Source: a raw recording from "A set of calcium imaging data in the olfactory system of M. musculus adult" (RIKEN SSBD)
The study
The authors use in vivo two-photon GCaMP imaging at several levels of the adult mouse olfactory system (sensory neurons, their axon terminals in glomeruli, mitral/tufted cells) to compare activity during nasal airflow and during odors at several dilutions.

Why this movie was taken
It is one trial of many, with benzaldehyde at 1:2000 (inferred from the file label 'bz2000'); a companion trial increases nasal airflow instead. It was filmed in olfactory bulb glomeruli; the labelled structures are inferred to be mitral/tufted cell dendrites. GCaMP variant not recorded. Artificial sniffing, one cycle per 0.6 s (inferred). Stimulus times are not recorded; onset at about 43 s is inferred from signal timing in sampled trials of the series, and the end is unknown. Both panels show the same 509 x 24 µm strip, 0.66 µm per pixel. Top: gray fluorescence, lightly smoothed. Bottom: dF/F against the mean of 36-41 s, 4 µm blur: black no change, red +30%, yellow +80%, white +150% or more, blue -25%, cyan -50%. Detector offset is not subtracted; motion and bleaching are not corrected. 264 frames, 0.106 s apart, each the mean of 3 scans, cover 36.0-63.9 s of a 70 s recording.

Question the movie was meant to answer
Does glomerular calcium signal change during the odor trial, where along the strip, when, and does it vary with the sniff cycle?

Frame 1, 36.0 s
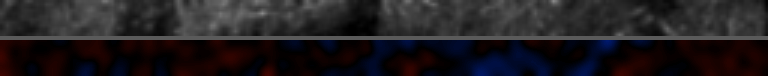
This strip crosses the glomerular layer of the olfactory bulb, where axons of sensory neurons sharing one odorant receptor converge and release glutamate onto mitral and tufted cell dendrites. The GCaMP is probably in those dendritic tufts. Their fine-textured neuropil forms four patches, roughly 65-165 µm long within the strip and separated by dimmer gaps that may hold unlabelled juxtaglomerular cells or vessels. Adult mouse glomeruli have a median diameter near 78 µm [PMC12686850], so the long central patch probably contains more than one. Depolarization and spikes let calcium into the tufts, so GCaMP reports their activity, smoothed by its own kinetics. Periglomerular and short-axon cells normally inhibit the tufts [PMC6565375], so an odor can suppress some glomeruli while exciting others.

Artificial sniffing draws air through the nose about every 0.6 s. Airflow alone can drive sensory neurons, some of which are mechanosensitive, so the trial asks what benzaldehyde adds to a bulb already receiving rhythmic input.

The tufts are at rest, about 7 s before the inferred odor onset. Calcium departs only weakly from baseline, slightly low in parts of the long central patch and slightly high toward both ends, with no glomerulus standing out as a unit. Such mottling could be sniff phase, spontaneous activity, noise or slight motion; one frame cannot separate them.

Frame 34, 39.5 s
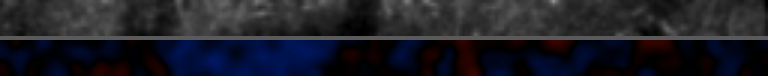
The tufts are still in their airflow-only state, and their calcium already rises and falls with the sniff. In the patch between the two dark gaps it peaks about every 0.6 s, at 36.2, 36.9, 37.5, 38.0, 38.5 and 39.2 s, swinging by about 9% from low to high. The even, roughly 6-8% dip across that 115 µm patch at 39.5 s is the trough after the last of these peaks. The long central patch carries a weaker, less regular rhythm of about 5%, and the far-end tufts carry almost none.

Such unequal rhythm is expected if glomeruli differ in how strongly their sensory neurons sense airflow; in other work about half of the glomeruli respond to airflow at the nerve terminals, and about 80% receive dendrites of airflow-responsive mitral cells [PMC13116878]. Tufts in one glomerulus share receptor input and are coupled to each other, so they rise and dip together.

These swings are sniff-paced and not a lasting suppression. The neuropil stays in register to about 0.1 µm, and a rhythm that differs between patches is hard to explain by the tissue moving as a whole.

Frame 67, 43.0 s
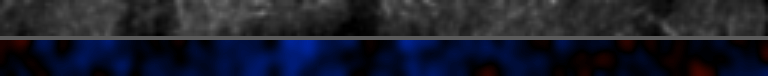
The tufts show no odor excitation yet: at 43.0 s, around the inferred onset, no glomerulus has risen as a unit. Calcium is mildly below baseline across much of the strip, by about 5-7% in the patch between the two dark gaps and just beyond the darker one, and by up to 12% in spots. This is mainly the trough of the airflow rhythm, which continued through the interval with peaks near 41.0, 41.6, 42.2 and 42.8 s.

This trough is deeper than most, because the patch's sniff-averaged calcium has also slid a few percent below its baseline mean. A small loss of airflow drive, slow inhibition or slight focus drift could cause that slide. Because the low values precede the inferred onset, they are not good evidence of odor suppression.

At 41.3 s one thin process near the far end brightens alone, having started at about 41.1 s, and largely fades within half a second. This is probably a spontaneous transient in a single neurite, though a bright fibre slipping briefly into focus would look similar. Its neighbours do not join in, and this region otherwise shows no sniff rhythm.

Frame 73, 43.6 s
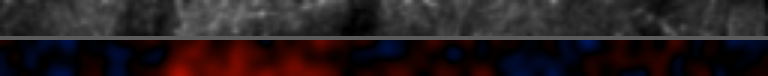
The tufts of the patch between the two dark gaps have switched on together, the first clear candidate for an odor response. Their calcium is still slightly below baseline at 43.5 s, then about 0.1 s later it is up by roughly 5-15% across nearly the full 115 µm, strongest on the side away from the darker gap. The rise stops near the patch's borders, and the raw neuropil brightens without shifting, so motion is an unlikely cause.

Probably an inhalation carried benzaldehyde to sensory neurons feeding this glomerulus, or a few abutting ones. Their synchronous glutamate release, perhaps amplified by external tufted cells and dendritic coupling, would lift the tufts as a unit. The rise starts near the low point of the patch's airflow rhythm, when its next upswing was due, so its small size alone could still be airflow; what argues for odor is that it begins from a trough and is already above the usual crest.

Beyond the darker gap, the long central patch merely recovers from its dip to near baseline by 43.3-43.5 s. Persistence over later sniffs would separate an odor response from a spontaneous burst.

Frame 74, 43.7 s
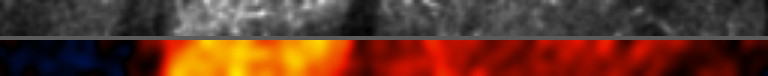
The tufts between the two dark gaps are now firing hard together: in 0.1 s their calcium climbs from about 5-15% to roughly 50-70% above baseline, far beyond any crest of the airflow rhythm. The side next to the darker gap, which had risen least, has nearly caught up and crosses its half-height within about 0.02 s of the other side, so the whole patch behaves as one recruited unit. Such a steep rise suggests a synchronous spike burst, probably receptor-driven glutamate release amplified by external tufted cells and dendritic coupling.

The long central patch, which I had described as merely recovering, now joins, about one frame later and more weakly, at about 15-25% along its whole length, with the far-end tufts only just starting to rise. Its receptors may be less sensitive to benzaldehyde, or light scattered from active neighbours may contribute. Tufts beyond the wide gap stay slightly below baseline, so the response is selective and a strip-wide focus or brightness change is unlikely. Whether it tracks inhalation needs later sniffs.

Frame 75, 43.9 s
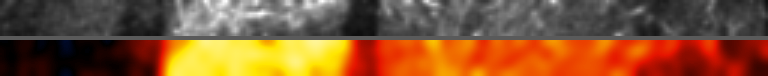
The tufts of the long central patch are now strongly recruited: in about 0.1 s their calcium more than doubles its rise, from about 20% to 40-60% above baseline, for some 165 µm beyond the darker gap. Past that the rise drops to about 10-30%, probably where a later-responding glomerulus begins.

I suggested scattered light might contribute here, but the darker gap stays at only 20-30%, below the tufts beyond it, so most of this signal must be local. The later, weaker rise fits glomeruli whose receptors bind benzaldehyde less well, or whose tufts receive input slightly later.

The patch between the dark gaps reaches about 75-110% and is now nearly even, but it gained less than in the previous step. Its spike burst may be easing, perhaps through periglomerular inhibition, while calcium and slow GCaMP still accumulate. Beyond the wide gap, tufts only return to about baseline, so the response remains selective.

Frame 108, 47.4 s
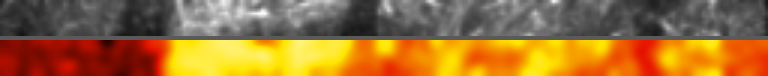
The tufts have passed their peak into a sustained response that now clearly pulses with each sniff. Calcium reaches about 140% above baseline between the dark gaps and in the long central patch by 44.6 s, then both rise and fall together every 0.6 s by some 25% while their mean sinks to about 100% and 80%. Each inhalation probably delivers a fresh volley of receptor input on top of a slower tonic rise. Elevation across about six sniffs, at far more than the earlier airflow rhythm, favours an odor response over a spontaneous burst.

The far-end tufts jump to about 100% at 44.2 s, fall by a third within 0.3 s and settle at a mean of 40-55%. They had no airflow rhythm, but now pulse out of step, peaking about 0.25 s after the other two patches, so at 47.4 s the centre is in a trough while they are near a crest. Mitral and tufted cells elsewhere respond at diverse times after inhalation [PMC6597857]; inhibition from the stronger neighbours could also delay them.

The slow decline probably reflects receptor adaptation, which reduces bulb responses during long odor exposure elsewhere [PMC4585128], plus GABAergic inhibition. Tufts beyond the wide gap, silent at first, now hold a weak 15-30% rise that follows the sniff, from delayed input or partly out-of-focus light.

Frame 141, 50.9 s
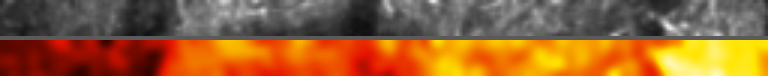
The glomeruli now follow separate slow courses beneath a shared sniff rhythm. Averaged over each sniff, tufts between the dark gaps keep losing calcium, from about 100% to 60% above baseline, yet each inhalation still moves them by about 25%. Their tonic drive is therefore fading, through receptor adaptation or periglomerular inhibition, while the sniff-by-sniff volley holds. The long central patch, which earlier declined at least as fast, stays near 75-80% and keeps pulsing by about 30%; its low values at 50.9 s are the trough of a cycle. Its stronger spots stay in place, which suggests lasting differences among its tufts.

Past the small dark spot, the far-end tufts climb from a sniff mean of about 45% at 48 s to 75% at 50.9 s, back to their initial level, still pulsing nearly opposite to the other patches. This group rises while its neighbours fade, so it is probably a separate glomerulus. In the companion airflow trial it neither responds nor pulses, so airflow alone is an unlikely cause. Late-building odor input or release from inhibition could explain it. The neuropil here slipped about 1 µm near 47 s, before the climb, so a local focus change cannot be excluded.

Beyond the wide gap, tufts stay near 20-25%, pulsing weakly.

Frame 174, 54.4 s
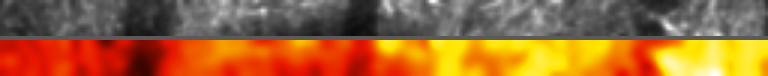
The glomerular network is redistributing activity rather than returning to rest. Tufts beyond the wide gap climb gradually from a sniff mean of about 20% to 30% above baseline over some six sniffs. I had suggested out-of-focus light as one source of their weak signal. That now looks less likely, because the gap beside them stays dim and the active patch across it is still fading. Slow build-up of receptor input, or release from inhibition as the strongest early responders quiet, could raise them, though slow focus drift remains possible.

Tufts between the dark gaps decline from about 60% to 45%, more slowly than before. The long central patch holds near 75-85%, highest around 53 s. Both still pulse every 0.6 s by about 25-30%, so over some 18 sniffs since onset the volley evoked by each inhalation has hardly weakened while the tonic level fell. The far-end tufts dip slightly near 51.5 s, then reach a sniff mean of about 85%, with crests just above 100%, and keep their nearly opposite timing. Opposite timing in neighbouring patches argues against a shared brightness artefact, and the tissue moves by less than about 0.1 µm at the sniff frequency.

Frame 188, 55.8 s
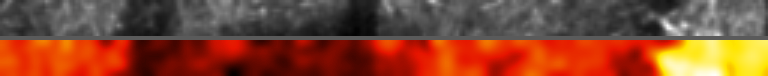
The two patches that the odor recruited first now lose calcium together and miss their next upswing. Until 55.4 s their tufts pulse with the sniff, with crests at 54.1, 54.8 and 55.4 s. After each crest calcium normally bottoms out about 0.3 s later and then climbs; this time it keeps falling, and at 55.8 s it is well below any earlier trough: from about 50% to 15% above baseline between the dark gaps and from about 80% to 35% in the long central patch.

A volley that fails to arrive about 12 s, or 20 sniffs, after onset suggests that odor delivery has ended. The companion airflow trial also drops back after about 12 s, which supports a fixed stimulus of that length, although no stimulus record confirms it. A strong pulse of inhibition could look the same at first.

The far-end tufts had their usual opposite-phase low at 55.3 s and are back near 100%, and tufts beyond the wide gap reach about 40%. Overall dimming is therefore unlikely, but tissue tilt is not excluded. Only persistence would establish odor offset.

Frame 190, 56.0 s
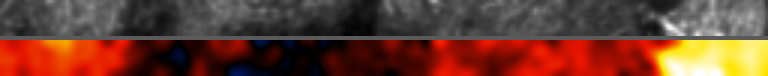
The tufts between the dark gaps have lost essentially all of their odor-evoked calcium. They slide in two even steps from about 15% above baseline to about 4%, and a few spots dip slightly below. The long central patch keeps falling too, from roughly 35% to 23%, while its 35 µm beside the darker gap drops further, to about 10%. That strip may belong to another glomerulus, or share inhibition with the patch across the gap.

The fall since 55.4 s is smooth and loses about two thirds of the signal every 0.3 s, and no crest appears at 56.0 s, where the sniff rhythm would have placed one. That fits spiking that has largely stopped while calcium is cleared and GCaMP releases it. Odor withdrawal or strong periglomerular inhibition could do this.

Far-end tufts nevertheless stand at about 100-110% and those beyond the wide gap at 35-40%, so these groups must outlast the odor if it has ended. Neither simple airflow drive nor a new off response easily explains the far end, since it ignores airflow in the companion trial and was active before the drop. Odor lingering in the nose, or release from the inhibition driven by its neighbours, could sustain it; a local focus change remains possible.

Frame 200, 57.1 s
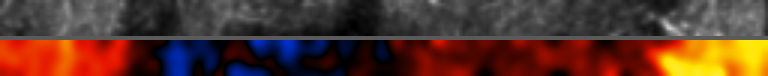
The tufts between the dark gaps have settled slightly below their airflow-only level, and the early odor response there has stayed off for more than a second, about two sniffs. Their mean is about 4-5% below baseline, with fixed spots at 10-15%. Their airflow rhythm is also nearly gone, down to about 1% per sniff from about 8% before the odor, so the undershoot reflects lost airflow-driven activity and not only noise or bleaching, which would leave most of the rhythm. Adapted sensory neurons or lingering inhibition could do this. The same patch also sinks below baseline after the companion airflow pulse, so an odor is not required.

The long central patch falls to about 15% by 56.4 s, then plateaus, while its strip beside the darker gap stays below 10%. Such a fast drop followed by a weak residue suggests that most synchronous drive ended while some tufts stay active. The large sniff-paced swings are gone from both patches, as expected once inhalations no longer carry much odor to their receptors.

The far-end tufts ease to roughly 65-85%, and those beyond the wide gap fluctuate around 30-40%. Persistence makes odor offset more plausible, but these two groups then have to outlast it.

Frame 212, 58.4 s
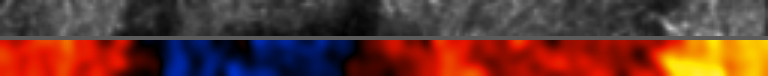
The tufts of the long central patch become modestly active again, while those between the dark gaps sink a little further. Central calcium rises from about 12-15% above baseline to 25% by 57.5 s, slips to 17% near 57.8 s, then returns to about 24%, and up to 60% in a small spot some 45 µm beyond the darker gap. So what I called a plateau was only a pause; renewed receptor input or easing inhibition could drive it. The strip beside the darker gap rises with this patch, which weakens my idea that it shares inhibition with the patch across.

The small central crests come roughly one sniff apart, near 57.5 and 58.1 s, close to crests of the far-end tufts. During the odor the central patch pulsed nearly opposite to that group, so its remaining rhythm may now be set by a different input, such as release from sniff-paced inhibition; two weak cycles are only suggestive.

Between the gaps, scattered dips merge into a nearly continuous 5-15% deficit. Lasting inhibition or adapted airflow input fits, and a similar deficit follows the companion airflow pulse, where the tissue stays in place. Far-end tufts hold near 70-85%; those beyond the wide gap dip briefly at 58.2 s and recover.

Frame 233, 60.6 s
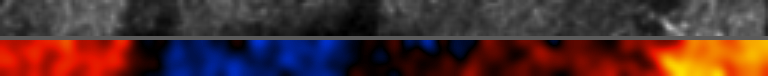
The tufts of the long central patch lose most of their renewed activity. Their calcium peaks near 30% above baseline at 58.7 s, dips to about 22% by 59.5 s, recovers to about 30% at 59.9 s, then falls within 0.7 s to roughly 0-15%, with a few spots slightly below baseline. The far-end tufts peak at the same moments at a higher level, about 80% at 58.7 s and 90% at 59.9 s, and end near 55%, so the two groups, nearly opposite in timing during the odor, now probably share some excitation or inhibition. A shared tilt or focus change is possible, although landmarks stay in place to about 1 µm.

The far-end tufts still pulse with the sniff, with an extra crest at 59.2 s, while the larger central crests lie two sniffs apart. The fall to 60.6 s outlasts half a cycle and reaches both groups, so it is a slower loss of drive on top of that rhythm. Because these tufts are still paced by the sniff about 4 s after the early response ended, odor lingering in the nose is a reasonable source, though nothing here measures it.

Between the gaps calcium stays about 10% low. Tufts beyond the wide gap ease to about 25%, then edge up to 28% as the centre falls, so this last drop is not strip-wide.

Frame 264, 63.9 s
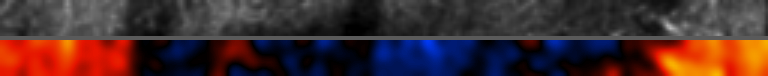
The tufts of the long central patch now fall below their airflow-only level, while those between the dark gaps recover. The central loss begins in the 60 µm beside the darker gap, below baseline by 61.7 s, and reaches most of the patch by 63.4 s, deepest at about 15-20% near the gap. Over the same seconds the deficit between the gaps shrinks from about 10% to near zero, with one spot slightly positive, and its airflow rhythm grows back to about 5% per sniff. Level and rhythm returning together point to recovery of airflow drive, and argue against bleaching. Inhibition or adaptation that outlasts excitation, arriving later where activity lasted longer, could explain the sequence. After the companion airflow pulse the central patch sinks to a similar depth, again with its strip beside the darker gap lowest, so this may be its general response to strong drive. Fine fibres emerging in the central neuropil leave a slight focus shift possible.

Far-end tufts rebound to about 70% at 61.1 s as the centre sinks, which weakens my idea of shared drive, then ease to about 50%. Those beyond the wide gap hold near 30-40%, still following the sniff weakly. So 20 s after the inferred onset, these two groups remain elevated while the earliest responders are at or below baseline.

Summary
Olfactory glomeruli gather axons from sensory neurons that share a receptor. Those axons release glutamate onto mitral and tufted dendrites (the inferred GCaMP site), while local interneurons inhibit both partners. From 36 to 43.5 s the tufts followed the 0.6 s sniff weakly, by about 9% between the two dark gaps, 5% in the long central patch and hardly at all at the far end. At 43.6 s the between-gap tufts rose together, reaching 50-70% above baseline at 43.7 s and about 140% by 44.5 s. The central patch followed about 0.1 s later and more slowly, then the far end, then the tufts beyond the wide gap.

For about 12 s, or 20 sniffs, the response pulsed with every sniff, by about 25-30% in the two early patches and similarly but nearly in antiphase at the far end. Beneath the pulses the between-gap mean fell from about 140% to 40%, the central patch held near 75-80%, and the far end climbed back to 85-110%. After 55.4 s the early patches missed their next pulse and decayed within about 0.7 s. The between-gap patch then sat about 5-12% below baseline and partly recovered; the central patch revived modestly and ended below baseline. The far end and the tufts beyond the wide gap stayed elevated at 63.9 s. Receptor adaptation and inhibition probably shape the declines.

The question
Yes: glomerular calcium changes during the trial, where and when are well resolved, and it varies with the sniff cycle. All regions are near baseline at 36.0 s, the between-gap patch leads at 43.7 s, the far end dominates at 50.9 s, the early patches are off or weak at 57.1 s, and the central patch is below baseline at 63.9 s. Sniff locking is weak before the odor, about three to six times larger during it, and reduced afterwards in the early patches. Tissue motion at the sniff frequency is too small to explain it easily. In the companion airflow trial the same strip responds in a different order of strength: central patch largest, far end silent. So the far-end response is hard to ascribe to airflow, whereas part of the other regions' response could be. Onset was inferred from signal timing, so latency from the valve and from inhalation cannot be measured, and one trial of each kind does not prove that benzaldehyde is the cause.

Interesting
1. Neighbouring glomeruli pulse at nearly opposite sniff phases during the odor: far-end tufts peak about 0.25 s after the others. Diverse mitral and tufted latencies are known from other work [PMC6597857]; later receptor input or sniff-paced inhibition from the active neighbours could produce it. I am confident of the timing, not of the cause. Nerve-terminal imaging in the same glomeruli and blocking GABA receptors would separate these.

2. Far-end tufts, which ignore airflow, rise as the first responders fade and stay active and sniff-paced after them (50.9, 57.1, 63.9 s). Odor lingering in the nose at a sensitive receptor, or release from inhibition, could do this. Confidence is high for the divergence, low for the cause, because this region slipped about 1 µm and focus drift remains possible. Repeat trials with a calcium-independent reference, odor measurement in the outflow and a dilution series would test it.

3. After the response the between-gap patch loses most of its airflow rhythm as it undershoots, and both return together. This points to adapted sensory neurons or inhibition damping airflow drive, not bleaching. Similar undershoots follow the airflow pulse, so odor is not required. Confidence is moderate. Known stimulus durations, blank trials and silencing of periglomerular or short-axon cells would test it.

